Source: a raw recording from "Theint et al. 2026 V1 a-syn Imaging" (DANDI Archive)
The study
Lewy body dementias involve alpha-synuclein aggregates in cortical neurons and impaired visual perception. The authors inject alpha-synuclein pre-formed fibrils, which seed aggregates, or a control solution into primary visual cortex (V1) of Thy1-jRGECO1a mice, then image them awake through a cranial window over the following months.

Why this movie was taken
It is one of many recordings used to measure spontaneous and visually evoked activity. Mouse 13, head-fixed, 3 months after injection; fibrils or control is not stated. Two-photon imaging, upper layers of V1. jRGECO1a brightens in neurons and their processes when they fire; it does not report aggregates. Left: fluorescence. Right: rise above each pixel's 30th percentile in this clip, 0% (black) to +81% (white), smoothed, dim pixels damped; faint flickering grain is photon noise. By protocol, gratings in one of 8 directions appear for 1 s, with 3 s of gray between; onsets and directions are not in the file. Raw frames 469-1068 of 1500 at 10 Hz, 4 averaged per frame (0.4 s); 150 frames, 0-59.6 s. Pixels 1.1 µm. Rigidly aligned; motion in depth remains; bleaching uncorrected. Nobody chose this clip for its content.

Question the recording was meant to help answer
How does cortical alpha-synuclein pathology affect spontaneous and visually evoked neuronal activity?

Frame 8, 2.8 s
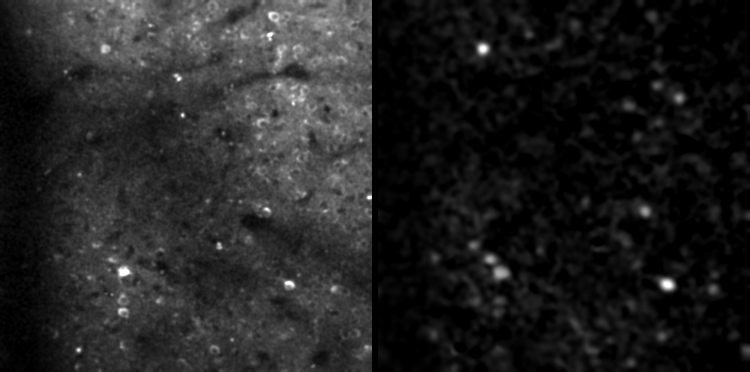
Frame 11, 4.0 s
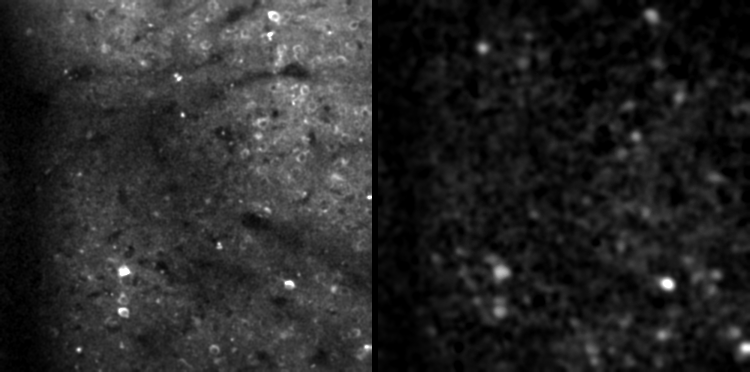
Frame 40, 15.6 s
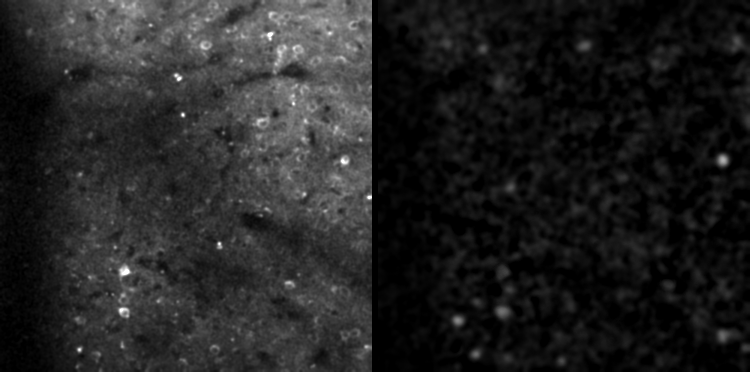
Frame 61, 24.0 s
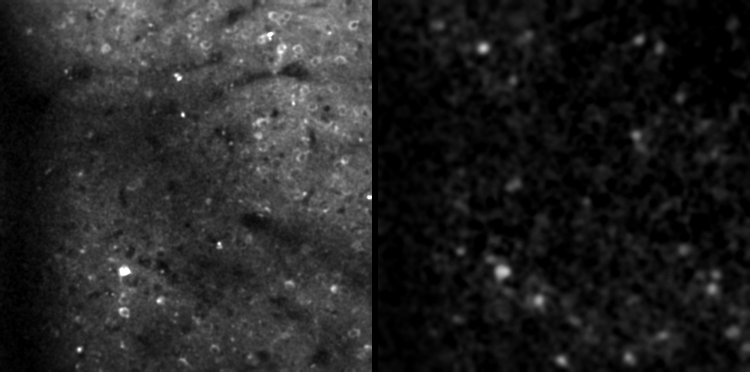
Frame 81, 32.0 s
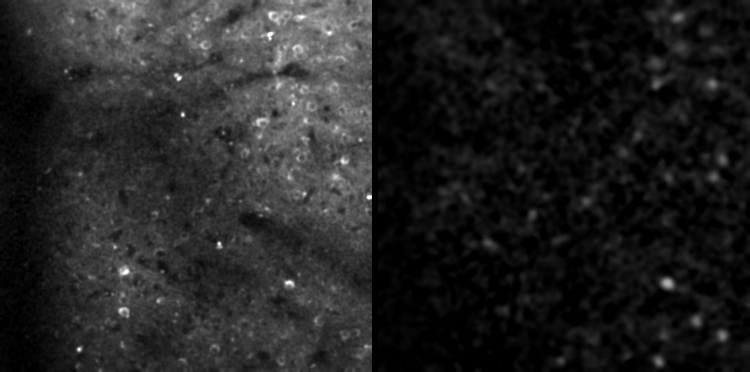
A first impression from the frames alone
Different cells light in the lull, before the pulse and in the pulse, so activity may tile the whole 4 s cycle. Seen: the upper-left soma is lit at 2.8-4.0, 11.6, 23.6-24.0 and weakly at 35.6 s, and is not prominent in the pulse frames shown. The soma below and right of the bright pair is lit at 24.0, 28.8, 47.6, 56.0 and 59.6 s. Others favour the weak early rise (0.8, 4.8, 16.8, 28.8, 44.0 s), and the tuned groups follow in the pulse. The notes call out-of-pulse firing spontaneous, but several of these cells keep a preferred phase. Inference: they may respond to grating offset or gray, rebound from suppression, or track elapsed time in a regular sequence. Scoring them as spontaneous would mix stimulus-locked firing into that measure.

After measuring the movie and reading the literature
Some visual neurons fire between gratings, not during
In this recording 45 of 94 reliably rhythmic spots the size of a cell in the mouse's visual cortex were brightest in the later part of the gray pause and on average dimmed when a striped pattern appeared; the spots form two main groups and do not fill the four-second cycle evenly.

What cannot be tested comes first: onsets are not logged, the interval is fixed, and the source paper could not be opened. Cause therefore stays inferred.

The first reader saw cells lighting outside the main pulse at a preferred time. That holds for most of the named cells: upper-left, upper bright, lower-right and right-centre are all locked. The soma below and right of the bright pair is not reliably locked after subtraction (p=.065).

Activity follows the 4 s cycle, with no locking at neighbouring periods. The grating can be placed because cells in bins 3-5 repeat their pattern after eight cycles, as expected if eight directions ran in fixed order. After requiring the same phase with and without neuropil subtraction, and merging duplicate ROIs, 94 remain: 46 grating, 3 early gray and 45 late gray. This is two main groups, not even tiling. The apparent lull class is mostly ring subtraction lifting traces while neuropil sinks; a few cells, best (39,262), do fire soon after the grating.

Late-gray ROIs fall when the grating comes. Chosen on half the cycles and tested on the other half, 32 of 33 and 29 of 31 fall, about 60% of them individually significant in both raw and subtracted traces. My earlier 13 of 13 cycles was partly guaranteed by the selection. Before the grating they carry no detectable direction signal, but during it they carry a weak one in this movie (0.15), so the fall is not wholly independent of direction.

The pattern is clear in 2 of 5 other movies (5784, same mouse; 5795, mouse 271), weak in 5783 (6 of 33), nearly absent in 6290 (1-3 of 21) and untestable in 6000. It is not shown to be general among these mice.

The simplest account, about 0.7, is stimulus-inhibited neurons recovering in gray. Such excitatory cells are described in naive passive mice and attributed to relaxation (PMC13496207), and V1 gray-period ramping exists before training (PMC10849505). Anticipation is not excluded: 32 of 45 ROIs climb to onset here, but 10 of 23 and 1 of 6 do so in the later movies of this mouse. Nothing here bears on synuclein.

The practical point survives narrowly: in these grating clips much gray-period firing is stimulus-locked, so scoring it as spontaneous would mix the two. Whether the authors did so is unknown.

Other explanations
1. Even tiling of the cycle (about 0.05). For: late-gray centroids reproduce between odd and even cycles (r 0.70 main, 0.63 in 5784, 0.54 in 5795; 5783 0.72, n=6, p=.07). Against: spread is 0.17-0.33 s and early gray holds 3 of 94 ROIs. At 0.4 s per frame a finer sequence cannot be judged.

2. Anticipation or elapsed time (about 0.1). For: 32 of 45 late-gray ROIs are higher in the last pre-grating frame than two frames earlier (5795: 11 of 13). Against: 10 of 23 in 5784 and 1 of 6 in 5783. A published test with varied intervals argued for relaxation, in another area.

3. Grating-offset or rebound cells: fits a few. (39,262) peaks at bin 7 in raw and subtracted traces; early-gray counts after merging are 3, 1, 3, 4 in the main movie, 5784, 5783, 5795.

4. Ring-subtraction artefact: explains most lull ROIs. Not the late-gray fall, which holds out in raw traces (30-32 ROIs), though the raw fall partly shares the neuropil dip.

5. Depth motion or blood-volume change: lateral shift is small (at most 0.06 px by phase); depth motion and haemodynamics were not tested and may add to the shared dip.

6. Late-gray activity is an untuned ON response and the pulse an OFF response (about 0.05): onsets are unlogged; pulse length and tuning argue against it.

7. Averaging, smoothing or excerpting: four-frame averaging happens to give exactly 10 frames per cycle, which cannot create locking (other periods show none) but hides latency below 0.4 s. The percentile baseline of the right panel was not used; I used the left panel with my own baseline. 60 s covers fewer than two full 8-direction rounds.

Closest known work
PMC13496207 (opened, passages), nearest: layer 2/3 imaging in passive awake mice. Same: stimulus-activated and stimulus-inhibited classes, the latter ramping up in gray; 17-24% of excitatory visual cells in three paradigms; present in naive mice, read as relaxation rather than prediction. Differs: medial visual area PM and parietal cortex, 0.2 s audiovisual static gratings, 0.5-2.5 s intervals, GCaMP8f, no synuclein.

PMC10849505 (opened, passages): V1 layer 2/3, 1 s grating sequences, 800 ms gray. Same: one population active about 300 ms after gray onset and another ramping to the end of gray, present at baseline. Differs: shorter gray, sequence training, no synuclein.

PMC7043888 (search summary only): VIP-cell dynamics with experience; different cell type.

Left as new: only the setting (3 s gray, Thy1-jRGECO1a mice of a synuclein study), not the phenomenon.

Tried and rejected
My first test, 'group mean falls in 13 of 13 cycles', was partly built in, because ROIs were chosen for peaking before the grating; replaced by held-out selection. In raw traces that test gave 13, 12, 10 and 12 of 13 (main, 5784, 5783, 5795). ROI counts contained duplicates (101 to 94). Even tiling: rejected. Lull as a third large class: mostly artefact. Late-gray cells wholly direction-blind: not supported. Uniform ramp to onset: not in 5784 or 5783. Other fold periods: no locking. Not run: single-cell direction tuning, since 15 cycles give one or two repeats per direction; depth-motion test.

